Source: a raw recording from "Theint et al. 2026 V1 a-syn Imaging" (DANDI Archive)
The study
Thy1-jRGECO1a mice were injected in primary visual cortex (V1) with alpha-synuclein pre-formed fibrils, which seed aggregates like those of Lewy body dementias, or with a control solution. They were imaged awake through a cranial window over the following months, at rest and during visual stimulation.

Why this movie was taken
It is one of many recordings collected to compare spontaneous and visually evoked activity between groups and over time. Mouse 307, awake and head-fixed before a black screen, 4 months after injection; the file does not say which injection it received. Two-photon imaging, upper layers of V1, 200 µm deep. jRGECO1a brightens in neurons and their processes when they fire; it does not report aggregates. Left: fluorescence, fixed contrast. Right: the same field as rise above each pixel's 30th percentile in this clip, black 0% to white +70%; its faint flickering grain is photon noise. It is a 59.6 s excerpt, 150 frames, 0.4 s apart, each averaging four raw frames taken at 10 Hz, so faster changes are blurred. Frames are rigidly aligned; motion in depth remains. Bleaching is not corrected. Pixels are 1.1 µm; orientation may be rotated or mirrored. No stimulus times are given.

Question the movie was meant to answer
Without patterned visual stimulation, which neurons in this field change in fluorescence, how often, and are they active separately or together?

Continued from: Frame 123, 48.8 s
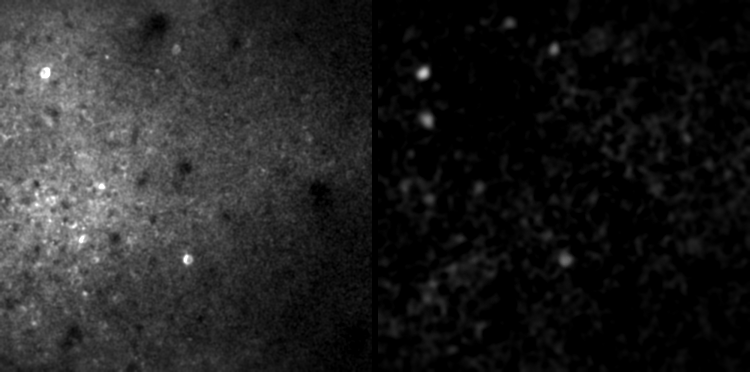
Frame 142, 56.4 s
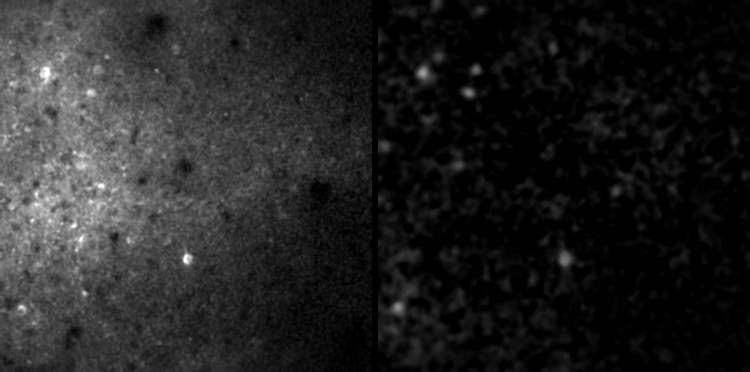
The recurrent neuron on the brighter side fires again. Its soma is weak and ring-like by 50.0 s, moderately raised at 51.2 and 52.8 s, stronger at 53.6 s, filled and near the limit at 54.0 s, weak at 55.2 s, strong at 56.0 s and moderately raised at 56.4 s. It is raised at 52.8 s while the persistently bright cell is at its dimmest, and is stronger at 54.0 s than at 53.6 s, when that cell peaks. Repeated bursts with clearance between them therefore fit better than depth movement. The neighbour below peaks at 53.6 s with the persistently bright cell and weakens at 54.0 s as the recurrent neuron strengthens, so it follows depth rather than shared input.

Other neurons appear briefly. The triangular soma that fired at 36.8–38.4 s flashes near the limit at 49.2 s; a ring-shaped soma with an adjacent spot follows at 50.0 s, one at the field's edge at 51.2–52.0 s, another on the brighter side at 53.2 s, and a close pair, the one active at 32.0 s, weakly at 56.4 s. The cell near the top vessel, raised at 51.2 s, follows depth as before. Broad neuropil rises, perhaps arousal-linked, accompany 51.2 and 53.2 s. Neuropil is quiet at 54.0 s, so the recurrent cell's strongest burst needs no field-wide input.

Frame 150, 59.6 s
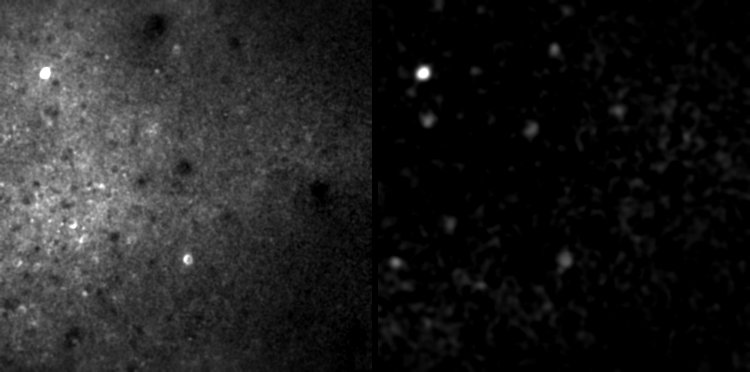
The recurrent neuron on the brighter side ends the clip in another strong burst. Its signal fades from 56.4 to 57.6 s, but its soma remains a faint ring at 58.4 s, then fills beyond the display limit at 59.2 and 59.6 s. Spikes probably reload its calcium, since the ring was already in view and neuropil there is quiet. The neighbour below was raised at 56.8 s as the recurrent cell weakened. It rises again at 59.2 s, when the persistently bright cell peaks, and is already fading at 59.6 s while the recurrent cell stays beyond the limit. Depth movement therefore explains the neighbour, not coupling.

Other neurons appear briefly: one beside the lower vessel at 57.6 s, and two well-separated somata at 58.4 s, one triangular. The latter accompany a broad neuropil rise from 58.0 s, possibly arousal-linked or movement-related, that has gone by 59.2 s.

Over the minute, activity is mostly sparse and staggered. A handful of neurons return several times, and the group that switched on at 32.0 s with the neuropil is the best candidate for shared recruitment. Movement in depth still prevents a firm event count.

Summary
In this awake V1 field, spikes admit calcium that brightens jRGECO1a in pyramidal-cell somata and processes; pumps and buffers clear it within a few tenths of a second, so most bouts last one to three frames. Most labelled neurons stayed quiet while a few fired in brief bouts, in changing sets but with repeated returns. One brighter-side neuron was strong at 0.8–1.2, 21.2, 27.6, 34.0–35.2, 40.0 and 46.0 s; another at 5.2–6.0 and 28.4–31.2 s. The soma above the persistently bright cell fired from 15.2 to 18.4 s and at 40.0 and 43.2 s, and the soma beside the central vessel from 23.2 to 26.4 s. A ring-shaped neuron burst at 32.8, 37.6, 45.6, 48.4, 54.0 and 59.2–59.6 s, with weaker bouts between.

Neuropil rose and collapsed repeatedly, by nearly 30% at 23.6 s and 16% at 32.0 s. The tissue then stayed displaced in depth from about 24.8 to 30.8 s while neuropil was near its usual level. Depth shifts, betrayed by the persistently bright cell, brought some cells in and out of view but do not track the neuropil.

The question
The movie answers partly. Scattered somata change fluorescence, about three-quarters of the detected sites lying in the brighter half, where detection is also easier. Most sites have one or two candidate events; a minority have four or more. Only a few are active at once, mostly separately or staggered. The clearest exception is 32.0 s, when about ten to a dozen switched on in one frame with the neuropil, more than shuffled timing usually gives; 9.2 s is borderline, and 23.6–24.8 s is crowded but mixed with displacement. Apparent partners can mislead: the neighbour of the recurrent ring-shaped neuron and the ring near the top vessel mainly follow depth. Rates cannot be given firmly, and nothing here shows an effect of alpha-synuclein.

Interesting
1. The ring-shaped neuron's bursts at 45.6, 54.0 and 59.2–59.6 s occur in quiet neuropil. It may be driven by a small local ensemble or be unusually excitable. Its firing is fairly secure, although its brightness also rises slightly with depth; the cause is a guess. Longer depth-corrected imaging, then targeted patch recording, could test this.

2. Broad neuropil rises are probably real input. They are uncorrelated with the persistently bright cell, and the displaced plane did not raise the neuropil; in another mouse viewing gratings, whole-field brightness followed the 4 s stimulus cycle. Because displacement followed the largest rise, arousal or locomotion may drive both. Confidence in a neural origin is moderate, in arousal low. Recording pupil and running with a calcium-independent second label would test this.

3. The persistently bright cell keeps high fluorescence without a clear burst; its swings mostly report depth. High expression, raised resting calcium or indicator trapped in lysosomes, reported for jRGECO1a (PMC4846379, PMC6181368), could explain its brightness; early cell stress is a further guess. Repeated z-stacks, lifetime imaging with a calibrated calcium sensor, and later staining for lysosomes and phosphorylated alpha-synuclein would help.

